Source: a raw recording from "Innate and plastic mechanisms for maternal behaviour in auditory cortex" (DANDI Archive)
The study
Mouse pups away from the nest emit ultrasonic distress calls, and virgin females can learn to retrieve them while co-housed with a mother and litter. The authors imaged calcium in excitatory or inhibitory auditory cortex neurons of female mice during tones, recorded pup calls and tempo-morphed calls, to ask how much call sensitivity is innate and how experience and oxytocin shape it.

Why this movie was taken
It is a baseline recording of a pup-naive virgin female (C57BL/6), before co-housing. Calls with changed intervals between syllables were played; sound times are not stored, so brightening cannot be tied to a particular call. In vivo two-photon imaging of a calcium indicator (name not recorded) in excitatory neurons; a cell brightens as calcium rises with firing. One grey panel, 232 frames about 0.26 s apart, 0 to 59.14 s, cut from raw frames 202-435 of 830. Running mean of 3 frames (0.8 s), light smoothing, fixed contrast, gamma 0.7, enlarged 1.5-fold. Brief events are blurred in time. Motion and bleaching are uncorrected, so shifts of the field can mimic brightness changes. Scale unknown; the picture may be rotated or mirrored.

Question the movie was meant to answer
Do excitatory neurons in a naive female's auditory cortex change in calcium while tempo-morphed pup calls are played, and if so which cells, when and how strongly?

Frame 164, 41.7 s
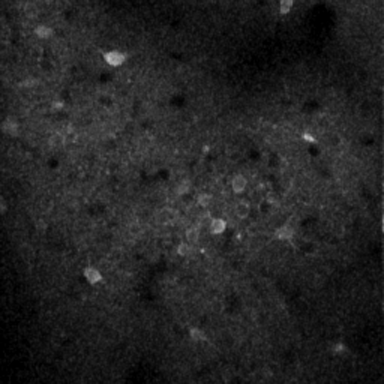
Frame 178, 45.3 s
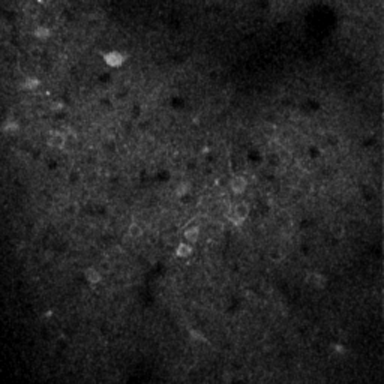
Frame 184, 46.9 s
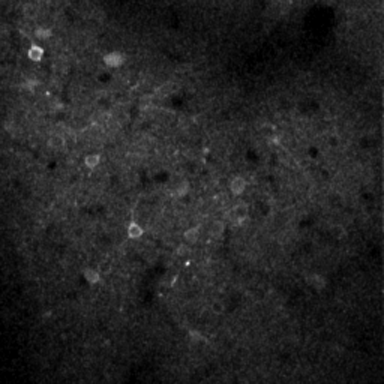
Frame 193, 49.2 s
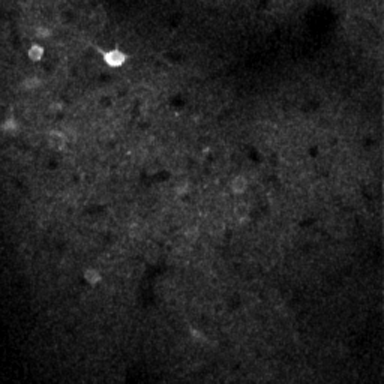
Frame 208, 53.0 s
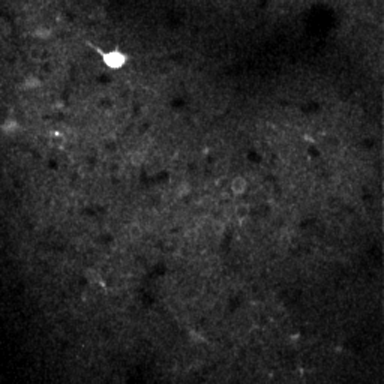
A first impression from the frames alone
Activity may travel across the field toward the upper left at 44-49 s. Seen: short processes light on the right-centre side near 43.8 s. The small neuron and the ring touching it are bright by 45.3 s, the ring with an upper dendrite by 45.6 s, the left soma and corner ring by 46.9 s, and the upper-left neuron jumps near 49 s. The order roughly follows position across the field, and the dark gaps stay put. Most of these cells were not active together before. Inference: this could be a travelling population event, a synaptic sequence, or cells with different latencies to sound. It just precedes the upper-left cell's long plateau. One occurrence could be a coincidental order.

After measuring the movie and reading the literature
Cells lit in turn, no wave shown
Several auditory-cortex cells in a mouse lit one after another at 44-49 s and seemed to trace a path to the upper left, but only the main rises of cell bodies lean weakly that way, while their first rises and the full set of active spots do not.

The movie shows excitatory neurons in the auditory cortex of a pup-naive female mouse while tempo-changed pup calls were played at unrecorded times. The first reader saw activity move from right-centre toward the upper left between 44 and 49 s. Deconvolution, a search of all 830 raw frames and alignment to sounds could not be done.

The cells do brighten: the small neuron and the ring touching it at 44.5-44.7 s, the ring with a dendrite at 45.6 s, the corner ring at 46.7 s, the left soma at 47.0 s, the upper-left neuron at 48.9 s. Movement, focus and the three-frame average do not make them.

The spatial order depends on which cells and which moment are timed. In favour, the half-rise of the main event in 20 of 57 automatically found cell bodies leans toward the upper left (R2 0.33, p 0.027), and 12 hand-picked bodies, mostly from the named sequence, do so more strongly (p 0.004). Against, the first rises of 20 cell bodies show no such order (p 0.23), 36 active spots show none (p 0.37), and adding three named cells that the detector missed does not change this (39 sites, p 0.26). The corner ring first rises at 45.57 s, with the ring with the dendrite; its late time is a second, larger rise. Elsewhere in this movie 11% of windows are as nominally significant for cell bodies. The tests find injected sweeps of 2-4 s in 96-100% of trials, but sub-second sweeps poorly.

In the one other movie with the same identifiable cells the order does not recur; there the upper-left neuron leads the left soma and small neuron.

Nor is a burst of neurons shown. Nineteen of 36 spots rise at 44.9-45.8 s and spots are more synchronous than chance, but many are processes. The excess fades when neighbours are thinned (p 0.026 at 30 px, 0.10 at 45 px) and is absent among 57 cell bodies. Four cells rise together again near 55 s, a group chosen after the fact; a six-cell repeat rested on small rises.

The nearest paper opened, PMC6737089, already reports coordinated scattered activity in mouse auditory cortex, and PMC10942589 that activation in turn can mimic a wave. The source paper could not be opened; its record does not mention waves. I judge this individual firing with some overlap that looked like a path; its cause is untested.

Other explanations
1. Travelling event toward the upper left over 4-5 s: about 8%. For: main rises of 20 automatic cell bodies, p 0.027; 12 hand-picked, p 0.004. Against: first rises of 20 cell bodies p 0.23; 36-39 sites p 0.26-0.37; not repeated in the same field.
2. Sweep under 1 s hidden by sampling: about 5%. For: low power at that speed. Against: no trend in 22-24 sites near 45.5 s, p 0.88.
3. Cells with different latencies to a call: about 30% as a contributor inside the best explanation. For: calls were played; four cells rise again at 55 s. Against: lags of 2-5 s are long and shrink the second time. Sound times missing, so untested.
4. Fixed synaptic sequence: about 5%. For: a six-cell order with rho 0.89 in windows starting 52.5-54.75 s, and 0.94 near 48 s in rec_15981188. Against: in the main movie two of the six rise by 7.8 and 6.2 levels (93rd and 27th percentile of earlier windows); in rec_15981188 five of the six are small, within or near the 90th percentile of ordinary windows, and only the left soma rises clearly.
5. Focus or tilt shift: about 2%. Against: dark-spot measure flat.
6. Averaging or excerpting of the raw data: about 1% for making the sequence. The running mean shifts times by at most 0.3 s; the clip is 234 consecutive raw frames.

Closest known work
Nearest, opened in passages: PMC6737089, two-photon imaging of pyramidal neurons in mouse A1 with ongoing and sound-evoked ensembles and heavy-tailed pairwise correlations, grouped irrespective of spatial location. Same: coordinated activity of scattered excitatory A1 cells. Different: 30 Hz, tones with known times, avalanche statistics, no pup calls. Left as new: nothing established; a possible four-cell group seen twice in one movie.
PMC10942589 (opened in passages): discrete populations activated in turn can look like a travelling wave. Same caution; different data (EEG simulation, analytical model, turtle cortex).
PMC6017807 (not opened, abstract): coordinated ensembles in rat A1 columns under anaesthesia.
PMC8632658 (not opened, abstract): two-photon with field potentials for propagating activity in barrel cortex.

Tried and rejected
Sliding plane fits over all spots: 16 of 54 windows in the main movie and 13-20 of 53-54 in others reach p<0.05, so simple shuffles are too lenient. Windows starting at 47-49 s do reach significance, but extend past the claimed one and slope later toward the bottom, opposite to the claim. The 20.7 s spot burst has a strong order in the reverse direction (rho -0.60).
Burst claim: 3 spot bursts in the main movie, and 8, 6, 6 and 3 in the others, pass a 5% limit; thinning to one spot per 45 px leaves 1 and 2 in the two same-field movies, and cell bodies in the main movie pass only at 0.3 s. An earlier statement that neurons fired in a burst was therefore withdrawn.
Order shared between bursts: none in 12 testable pairs, all from rec_15981188.
A fixed beat: no event autocorrelation peak above 0.12 in the main movie.
The first vessel-contrast focus proxy appeared to change, but its mask was not kept clear of the bright upper-left neuron; redone in a check.

